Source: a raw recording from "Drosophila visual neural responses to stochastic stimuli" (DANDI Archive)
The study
The authors alter ion channel expression in single cell types of the fly's motion-detection circuit and ask how the timing of excitatory and inhibitory inputs relates to the speed tuning of the direction-selective T4 (light-edge) and T5 (dark-edge) neurons. Mi4 is one of the inhibitory inputs to T4.

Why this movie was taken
It is one of many recordings collected to compare T4/T5 responses between manipulated and control flies. By its label (T4T5_GC6f_Mi4) this female is a genetic control: Mi4 driver, no manipulation. T4 and T5 in the optic lobe of the living fly carry GCaMP6f (brighter when calcium rises), imaged by two-photon at 930 nm. Left panel: fluorescence, fixed contrast. Right panel: dF/F against each pixel's 25th percentile in this clip, black -32.7% to white +229.8%, dim pixels damped. Shown are raw frames 1-780 of 12762, four averaged per frame: 195 frames, 0 to 59.69 s, about 0.31 s apart, assuming the stated 13 Hz (the series header says 3 Hz). Brief events are blurred by averaging; 1 px smoothing. Frames appear already motion-corrected, so black margins and jumps are possible; bleaching is uncorrected. Horizontal stripes or uniform flicker are probably stray stimulus light. Visual stimuli were used in the session, but what was shown during this clip is not stored. Scale and orientation are unknown; no structures are labelled.

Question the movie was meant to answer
Does T4/T5 calcium fluorescence change during the recording, and if so where, when and by how much?

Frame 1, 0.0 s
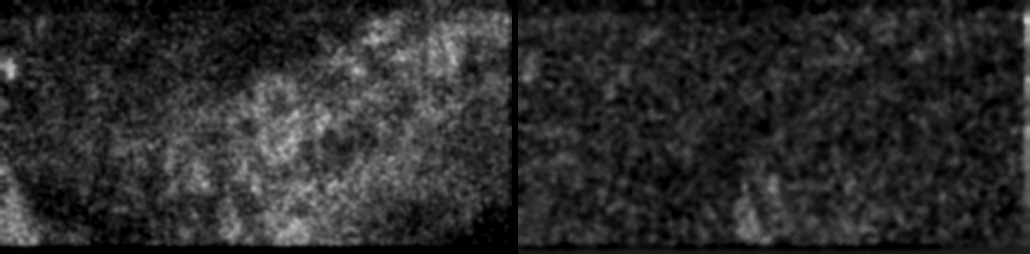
T4 and T5 neurons, the first strongly direction-selective cells of the fly's motion pathway, are close to rest here. GCaMP6f gives a dim, mottled glow along a broad oblique band, probably neuropil packed with fine T4/T5 processes, perhaps their lobula plate terminals, though no structure is labelled. The dF/F map is low almost everywhere. The exception is a small patch at the lower edge of the band, modestly above baseline, which may be a few neighbouring processes with slightly raised calcium; one frame cannot separate that from noise or small tissue movement.

From other work, each T4 cell samples neighbouring points in visual space through its medulla dendrites. Mi1 and Tm3 supply fast excitation, while Mi4, C3 and CT1 supply GABAergic inhibition on one side. Their relative timing sets which direction and speed depolarise the cell and admit calcium. T5 does a similar computation for dark edges in the lobula. The axons of both end in four lobula plate layers, one per preferred direction, and are retinotopic, so a local stimulus should raise calcium locally.

This fly carries the Mi4 driver without a manipulation, so its inhibition should be normal. It gives the reference against which altered Mi4 timing is judged.

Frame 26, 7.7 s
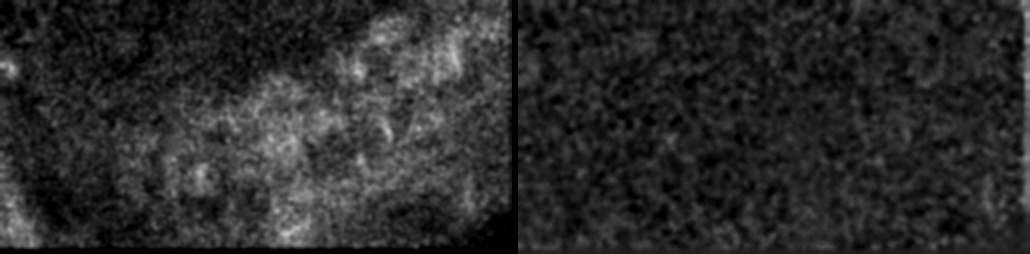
T4 and T5 stay close to rest through most of these 7.7 s, with no calcium rise that travels along the band or persists. The patch at the band's lower edge strengthens to well over a doubling at 0.3 s and is gone by about 1.2 s; a spot at the band's lower end brightens as it fades, and the middle of the band rises weakly near 1.5 to 1.8 s. At 3.7 s a second small patch brightens mid-band in both fluorescence and dF/F, and by 4.0 s it has sunk almost into the background.

A rise lasting only 0.3 s or so could be calcium entering a few neighbouring terminals after a brief depolarisation, spontaneous or driven by a local visual cue, but it is short even for GCaMP6f. The fluorescence also darkens just beside the patch, so a slight tissue shift explains it at least as well. The changes in the first second come with a brief, even glow over the whole field, perhaps stray light as the display starts.

The low activity is probably what intact inhibition and the lack of an effective motion stimulus would produce, but since the stimulus is unknown, it says nothing yet about Mi4's contribution.

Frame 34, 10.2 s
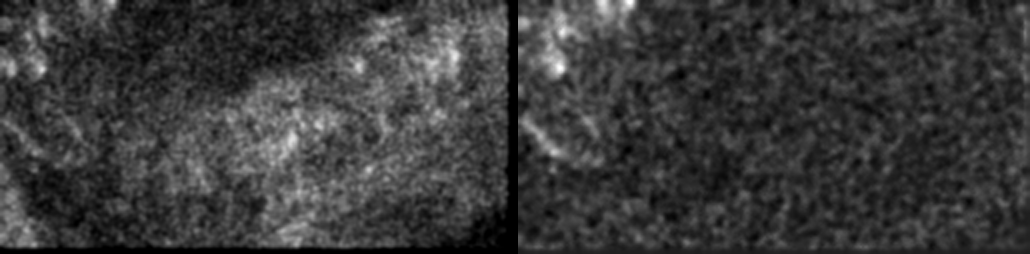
A small group of T4/T5 processes well outside the band, toward the corner of the field beyond its lower end, probably takes in calcium here, in the first clear, sustained change of the clip. The processes stay near baseline until about 9.2 s, when a faint rise begins. By 9.8 s beaded clusters are bright, and by 10.2 s a thin neurite below them has brightened along more of its length, with a second short process beside it. The brightest spots have at least tripled over baseline, while the band shows no local response.

From about 9 s an even glow also builds up across the whole field, by the same amount in bright neuropil and in the dark corner. Calcium in T4/T5 would not do that; stray light from a brightening visual stimulus probably does. If so, the cells are responding to light increase, which is T4's task.

Clusters joined to thin neurites suggest dendrites or terminals with their connecting fibres. Depolarisation of a few cells could open voltage-gated calcium channels in both, and retinotopy would keep a local drive local. Fibres may also have moved slightly in focus; a decay in place would favour calcium.

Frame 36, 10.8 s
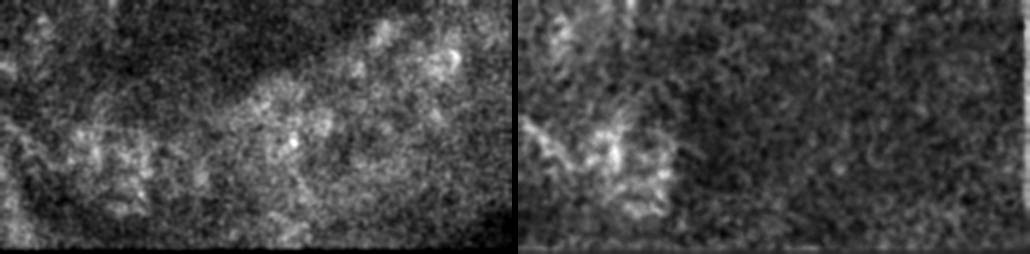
Calcium activity moves from one group of T4/T5 processes to the next. The first beaded clusters fade largely in place by 10.5 s, while the thin neurite stays bright. Processes at its end, nearer the band, begin to rise at 10.5 s, and by 10.8 s a branched patch extends further toward the band, its brightest spots probably at least doubled over baseline. The band itself stays near baseline.

The quick fading fits GCaMP6f as calcium is cleared, and fading beside a rise while the neurite persists makes calcium more likely than fibres simply entering focus. The image margin still shifts, so movement may contribute.

Because T4/T5 arbors are retinotopic, an edge crossing the eye could depolarise neighbouring cells in turn, giving this sequence; that is a guess without the stimulus record. The neurite brightening before the patch at its end might mean both belong to one cell, but different cells active in turn would look similar.

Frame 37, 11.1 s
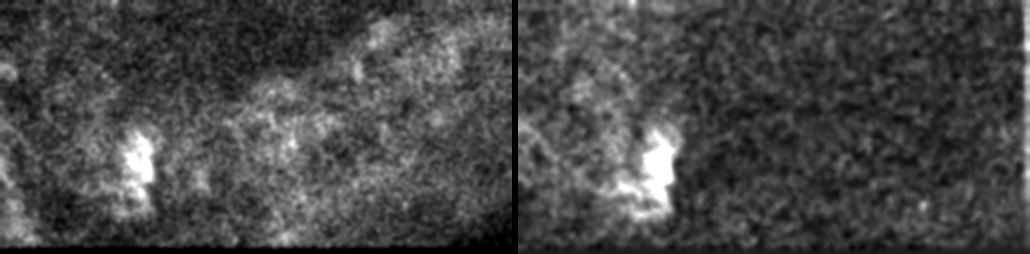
The calcium signal advances again toward the band and is now far stronger. Within one 0.31 s step, a compact, elongated cluster of T4/T5 processes at the band-facing edge of the active patch brightens past the top of the dF/F scale, so it has more than tripled over baseline. A short branch joins its lower end. The neurite and the branched processes behind it fade to a weak residual glow, and the band stays flat.

Three neighbouring groups have now peaked in turn in just over a second. That fits depolarisation passing through a retinotopic array, as a moving edge would produce, though the stimulus is unknown. The stronger peak may mean more cells firing together, or closer alignment with their preferred direction.

A sideways shift cannot easily explain it, since nothing this bright was nearby; a bright structure moving into focus could. The neurite's fading shows that its brightening was also transient.

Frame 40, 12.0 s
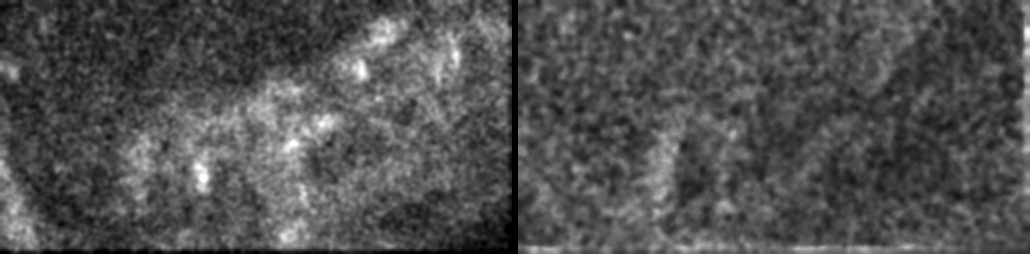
The strongly active T4/T5 cluster peaks, then empties of calcium signal as the first sites in the band begin to brighten. It is strongest at 11.4 s, when a small separate patch above it also rises for about one frame. It narrows in place at 11.7 s and has lost most of its signal by 12.0 s. By then a spot at the band's lower end and the bright spots along its upper edge stand about half above their resting fluorescence, so the activity may be passing into the band.

The cluster loses about three quarters of its signal in 0.6 s. That fits excitation ending and GCaMP6f letting go of calcium, with signal decay rates of 1 to 5 per second at 20 °C [PMC5138832].

The dF/F map shows the band as flat because the even glow, still growing over the whole field, raises the dim surroundings more in percentage terms. The band spots sharpen as they brighten, so a small focus change may add to their rise; it is less likely to explain the cluster, which grew and faded where it stood.

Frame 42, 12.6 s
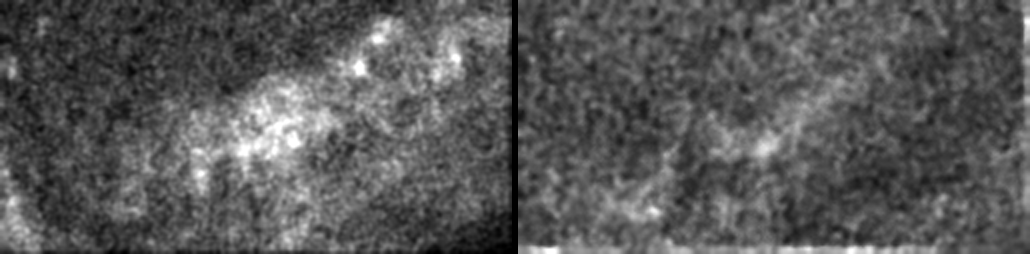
T4/T5 processes inside the band now probably take in calcium, the clearest response of the band itself so far. By 12.3 s a stretch along its mid-lower edge rises in fluorescence and dF/F. By 12.6 s the edge has a compact bright spot, its fluorescence probably about tripled, the mid-band around it has gained roughly three quarters over rest, and a weaker rise extends along the band away from the earlier cluster. The upper bright spots stay raised in fluorescence.

Activity has thus passed from the corner of the field, through the cluster, into the band in about three seconds, without a real gap. An edge moving over the retinotopic array would depolarise neighbours in this order. The even glow keeps rising over the same seconds, as it should if a bright edge were sweeping across a display and leaking some light into the image. A light edge drives T4, so T4 probably leads here, though the stimulus record is missing.

A second weak patch rises just below the faded cluster. The slightly shifting margin means movement could contribute to it, but the ordered spread argues against a shift of the whole field.

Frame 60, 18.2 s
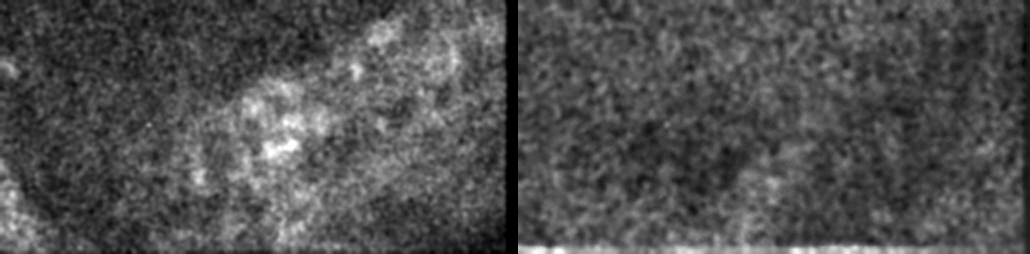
T4/T5 processes in the middle of the band reach their peak and then lose calcium signal slowly, over several seconds. Mid-band fluorescence is highest at 12.9 s, nearly doubled over rest. It is about 60% above rest at 14 to 15 s, still near that level at 16.6 s, and about 40% above rest at 18.2 s. The active site stays where it is: the beaded spots of the mid-band brighten and dim together, with no further advance along the retinotopic array.

This is much slower than the cluster outside the band, which emptied in under a second, and slower than GCaMP6f alone would give. Some drive to these cells may continue after the edge has passed, or calcium may be cleared slowly from terminals that were strongly loaded.

The even glow stops growing at about 13 s and stays high, so the display has probably stayed bright. Because that glow lifts the dim surroundings more in percentage terms, the dF/F map makes the band's response look weaker and shorter than it is. The flicker from step to step, and the faint streak below the band, recur with small shifts of the image, so they are probably movement added to the slow decay.

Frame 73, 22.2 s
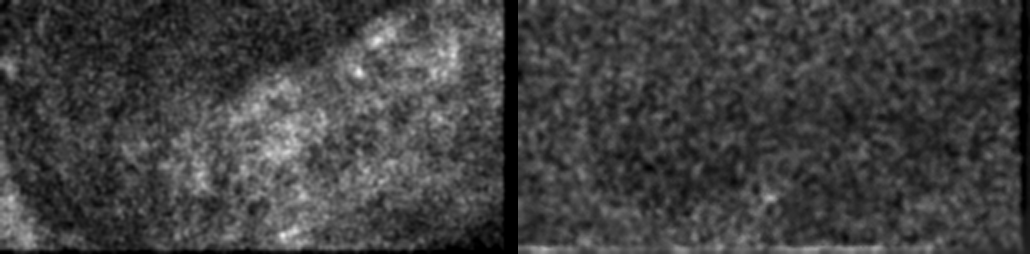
T4 and T5 finish returning to rest over these four seconds. The mid-band's leftover signal, about 40% above rest at 18.2 s, falls below 30% by about 19.4 s and is close to baseline at 22.2 s, and no new group shows a rise that spreads or lasts. The faint streak at and below the band's lower edge fades over the same time. At 18.8 s a small, weak patch rises outside the band's lower end and is nearly gone by 19.4 s; a few processes may have admitted a little calcium, but slight movement would look similar.

Bright spots in the band sharpen and blur, notably the upper ones at 20.0 to 20.3 s, for only a frame or two and without neighbours following, so this is more likely focus than calcium.

The even glow over the whole field holds until about 21 s and then begins to fall. If it is stray light from the display, the cells were quiet under steady brightness, as expected for neurons that need moving edges, and the scene is now darkening. Normal Mi4 inhibition may help keep T4 silent, but that cannot be tested here.

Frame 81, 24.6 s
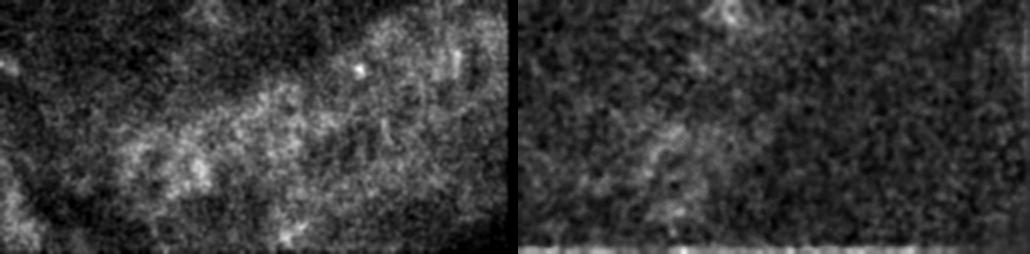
T4/T5 processes fire in a second travelling sequence, again starting outside the band's lower end and moving toward it. A thin line is faintly raised by 22.5 s and a weak spot on it by 22.8 s; this becomes a bright patch by 23.4 s, its brightest point at the top of the dF/F scale (at least tripled). By 23.7 s the signal reaches along thin, branched processes nearer the band; by 24.3 s that group has faded. A weaker, diffuse rise then appears nearer the band and occupies its lower end by 24.6 s.

A small group at the field's upper edge, outside the band, also brightens; by 24.3 s activity there sits further along in the same direction than at 23.7 s. Two separated sites advancing together suggest a broad edge crossing the retinotopic array, depolarising cells in turn.

This time the even glow over the field is falling, to about half between 21.5 and 24 s, where it rose during the first sequence. If the glow is stray stimulus light, a dark edge is now moving in the same direction, which would drive T5 rather than T4. Slight movement may distort amplitudes, but the ordered advance with fading behind makes calcium the likelier cause.

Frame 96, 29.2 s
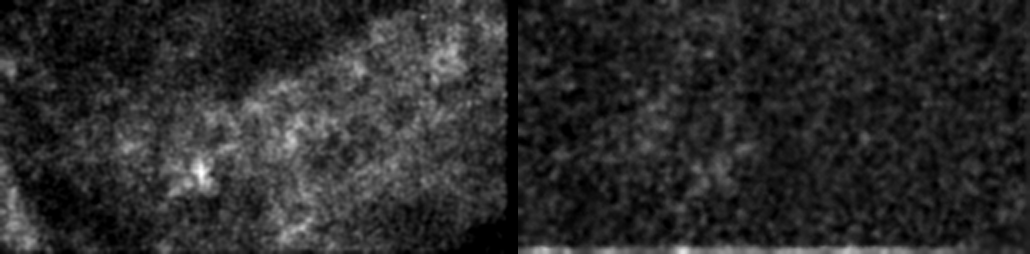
T4/T5 processes along the band's lower edge take up the travelling sequence and then hold their calcium signal for several seconds. By 24.9 to 25.2 s the diffuse rise at the band's lower end has become a row of bright spots further along the edge, the group more than doubled over rest. This order, from outside the band to its edge in about two seconds, resembles the first sequence, and the repeat makes a moving stimulus crossing the retinotopic array more plausible.

The row weakens only slowly. Its main spot is still about doubled at 27.1 s, drops to roughly half above rest by 27.7 s, and is about 70% above rest at 29.2 s. A diffuse patch just outside the band stays raised with it and strengthens briefly near 28.3 to 28.6 s. GCaMP6f alone would have cleared well before this, so weak drive may continue, or calcium may be removed slowly, much as in the mid-band after the first sequence. Changing focus could add to it.

At the field's upper border activity reappears further along by 26.5 to 27.1 s, so the second site probably keeps advancing, although it flickers at the image margin where movement is hard to exclude. The even glow sinks to its low level, as if the display were now dark.

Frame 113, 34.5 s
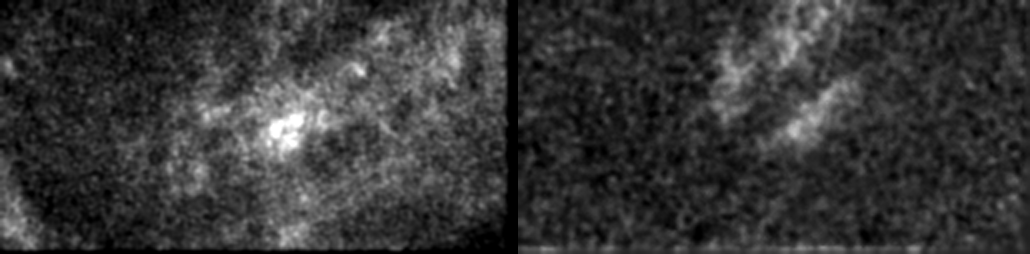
T4/T5 processes go from rest to a strong response at two sites almost together. The lower-end spot and the patch beside it, still half above rest at 30.2 s, fade out by about 31 s, and the cells stay flat through 33.5 s. At 33.8 s a small patch rises at the field's upper border, outside the band's upper edge. By 34.2 s it has grown, and an elongated strip inside the band, running along its length, has joined it. By 34.5 s the inner strip has at least doubled over baseline and the outer processes form a branched strip parallel to it, while the tissue between changes much less.

Depolarisation of many neighbouring cells within about half a second would do this. The two strips may be two layers of lobula plate terminals, or terminals and dendrites of the same cells, but no structure is labelled. The paired strips, with little movement of the image, favour calcium over tissue shift.

The even glow starts to climb again with the response, as in the first sequence, so a light edge and T4 are again likely. The rise begins at the opposite side, not outside the band's lower end, so the edge may now come from another direction.

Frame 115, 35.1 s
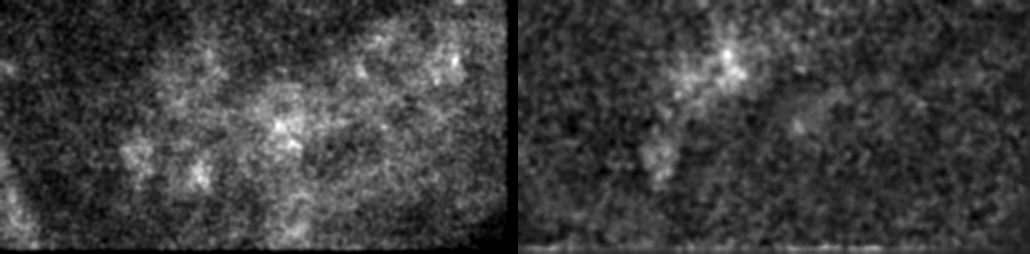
T4/T5 processes outside the band's upper edge pass activity along their own strip, while the strip inside the band loses calcium signal. At 34.8 s the outer strip is brightest at a branch point, where dF/F has about tripled, and its signal reaches further toward the band's lower end. By 35.1 s the part that rose first has faded and the branch point has broken into spots that stay bright. A separate patch near the band's lower end, where the strongest cluster of the first sequence lay, also rises in both fluorescence and dF/F. The inner strip weakens in place to one small spot, losing about half its signal between 34.5 and 35.1 s.

An ordered advance with fading behind fits a moving edge depolarising retinotopic neighbours in turn. It runs toward and beyond the band's lower end, whereas earlier sequences came from there, so motion may now be in roughly the opposite direction, though the stimulus is unknown. The strips' different time courses suggest separate cell groups or layers rather than parts of the same cells. Band texture also changes, so focus may alter amplitudes.

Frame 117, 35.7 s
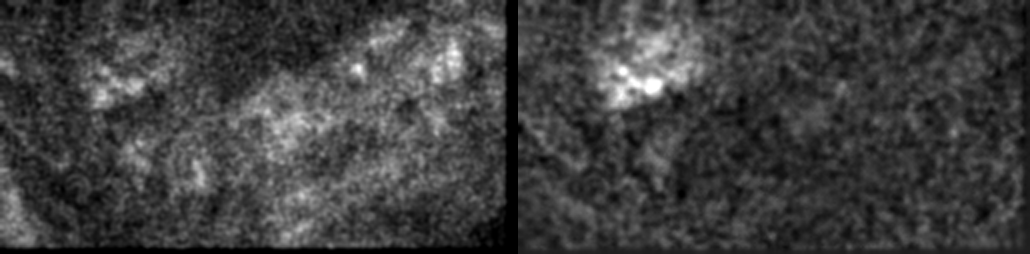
T4/T5 processes outside the band's upper edge keep handing activity to their neighbours, past the band's lower end, and the signal strengthens as it goes. The branch point bright at 35.1 s fades over the next two steps. Processes beyond it rise at 35.4 s, and by 35.7 s a beaded cluster further along exceeds the top of the dF/F scale, so has more than tripled. The bright spots in the band hold their places while the active site moves on, so tissue shift cannot explain the advance, though focus may alter its size.

The patch near the band's lower end peaks at 35.4 s, about doubled, and has mostly faded by 35.7 s without leading into the new cluster. It is therefore probably a separate group, perhaps in another layer. It responds far less than the cluster at the same place did in the first sequence, as direction-selective cells would if motion were now reversed.

Such an ordered, one-way handover fits a moving edge driving retinotopic neighbours, with the final peak probably reflecting more cells firing together. The inner strip is back near rest.

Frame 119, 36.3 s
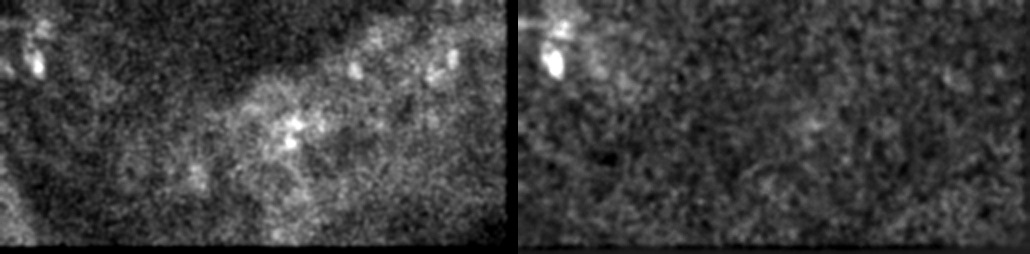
T4/T5 processes beyond the band's lower end take over the travelling calcium signal and carry it to the edge of the imaged field. By 36.0 s the beaded cluster has dimmed and an elongated patch just beyond it is active, with a weaker spot further on. By 36.3 s that patch has sunk to a faint glow, while the spot, holding its place, has risen past the top of the dF/F scale (more than tripled), with a second patch above it. This corner is where the first sequence began, so the same processes come last instead of first, and activity has crossed the array in the reverse order.

Because the spot starts weakly and then peaks where it is, its neighbours are probably depolarising in turn, rather than one bright structure sliding through. A moving edge crossing retinotopic cells would do this, and the loss of signal behind it suggests that drive at each point is brief. The stimulus is still unknown, and any further handover would lie outside the field.

The inner strip's site in the mid-band rises a second time, by about half over rest, as its spots sharpen. A second, weaker drive to those cells would fit, but focus may contribute.

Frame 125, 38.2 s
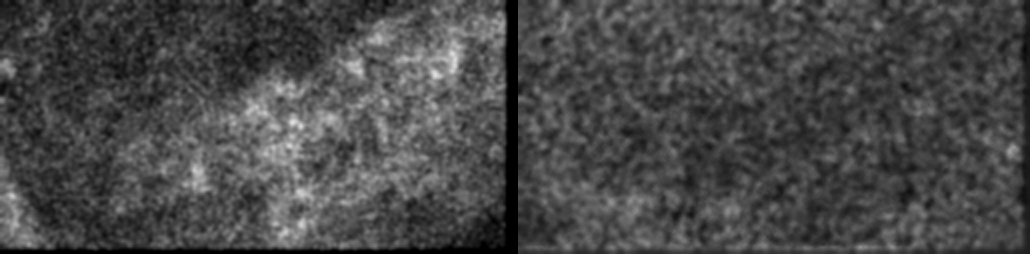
T4/T5 processes at the edge of the imaged field clear their calcium signal in place, and the whole population returns to rest. The spot that was off the top of the dF/F scale at 36.3 s has lost most of its excess by 36.6 s. The spot and the patch above it leave only weak traces at 36.9 s and are close to background by 37.2 s. A fast first drop and a short tail fit drive ending abruptly, followed by calcium extrusion and GCaMP6f unbinding, both of which take a few hundred milliseconds in other neurons.

The mid-band's second rise, still nearly half above rest at 36.6 s, fades with them and is close to baseline by about 37.2 s. No other group lights up through 38.2 s, so the cells show no rebound or lasting activity, unlike the slow mid-band decay after the first sequence.

The even glow over the field keeps climbing to 38 s, which makes the dF/F map uniformly grey without any calcium rise. If it is stray light, a bright edge is still filling the display but has left the part of visual space these cells cover. Normal Mi4 inhibition might help end the response, but that cannot be tested here.

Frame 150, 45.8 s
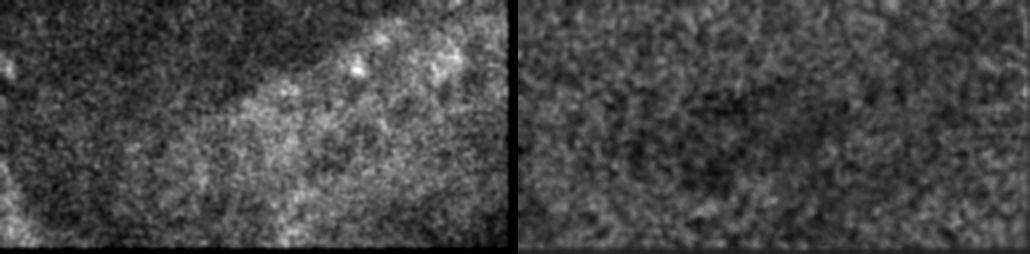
T4 and T5 stay near rest through these 7.6 s: no group of processes shows a calcium rise that spreads or lasts, either in the band or in the outer strip that carried the last sequence. The responses were therefore discrete episodes separated by quiet, as expected if effective motion drive comes and goes, though the stimulus is unknown.

For about half a second, at 40.3 to 40.9 s, the spot at the band's lower end and the mid-band brighten together, the spot by about 70% and the mid-band by about a third, and both are dull again by 41.8 s. Separate bright structures changing at once, with no order and no neighbours following, fit a brief focus change better than calcium, though a weak shared drive cannot be excluded.

The even glow stays high throughout, so if it is stray light the display is steadily bright and the cells ignore it. By 45.8 s the lower to middle part of the band looks dark in dF/F, but only relative to its surroundings: it is still about 20% above its own baseline, and the glow lifts dimmer tissue more in percentage terms. Calcium has not dropped there, so this is not evidence for Mi4 action.

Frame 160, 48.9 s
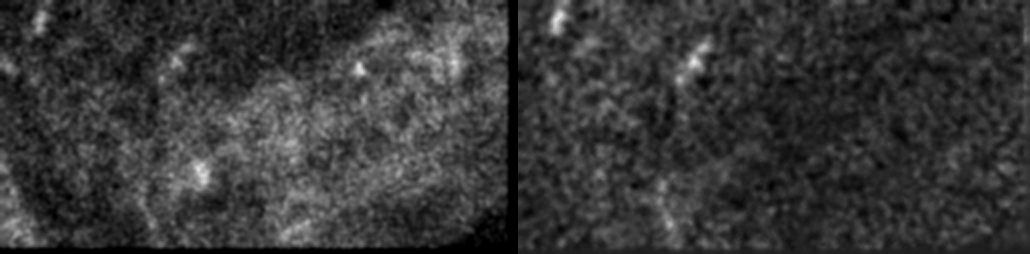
T4/T5 processes respond again after about eight quiet seconds, with activity shifting from the band to separate sites beyond it. A spot on the band's upper edge rises by 46.5 s and more than doubles by 46.8 s. By 47.4 s the rise is a broader, weaker patch nearer the band's lower end; at 47.7 s it lies outside the upper edge, with a bright branch at the field's border, and by 48.0 s the band is back near rest. By then a beaded strip outside the upper edge and a thin neurite beyond the lower end have brightened. Two spots at the field's upper border follow by 48.3 s, one of them in the corner.

This order, from band to corner, resembles the 33.8 to 36.3 s run and opposes the two earliest sequences. The even glow falls during it, most steeply after 48 s, so a dark edge moving in that same reversed direction, driving T5, would fit.

The strip and neurite stay in place until 48.9 s; the strip loses about a third of its signal. Slow clearance or continued drive could hold calcium up, but fibres entering focus are a rival. The band's lower-end spot is also rising, to about half above rest.

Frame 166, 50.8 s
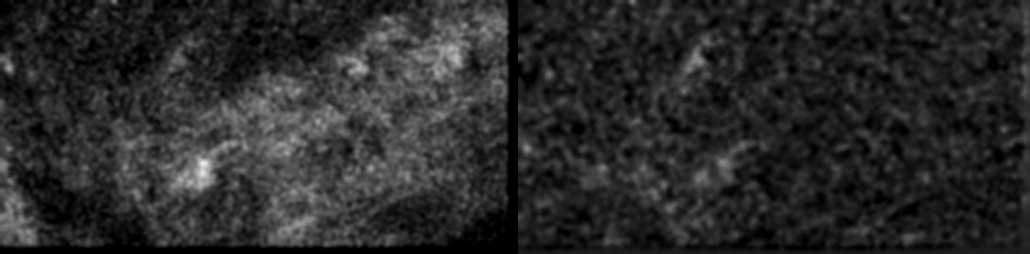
T4/T5 processes outside the band lose most of their calcium signal, while a group at the band's lower end keeps a sustained one. As the border spot seen at 48.9 s disappears, a separate spot further along that border rises by 49.2 s and fades in place by about 50.2 s. The beaded strip barely moves between those two frames, so tissue shift cannot explain the jump; neighbouring cells depolarised in turn probably can.

The strip and the thin neurite drop to a faint glow by 49.5 s, but both still flicker weakly until 50.5 s or later, so slow calcium clearance, weak continued input or changing focus must sustain this residue.

At the band's lower end fluorescence is about 70% above rest at 49.2 s, 85% at 50.2 s and still 80% at 50.8 s, when a short branch is visible beside the spot. The same spot held its signal for seconds after the second sequence, which also came as the even glow fell. A repeat at one site after both dimmings makes calcium, perhaps in T5 terminals driven by dark edges, likelier than a chance focus change, though the sharpening means focus may add to it. The rest of the band stays near baseline.

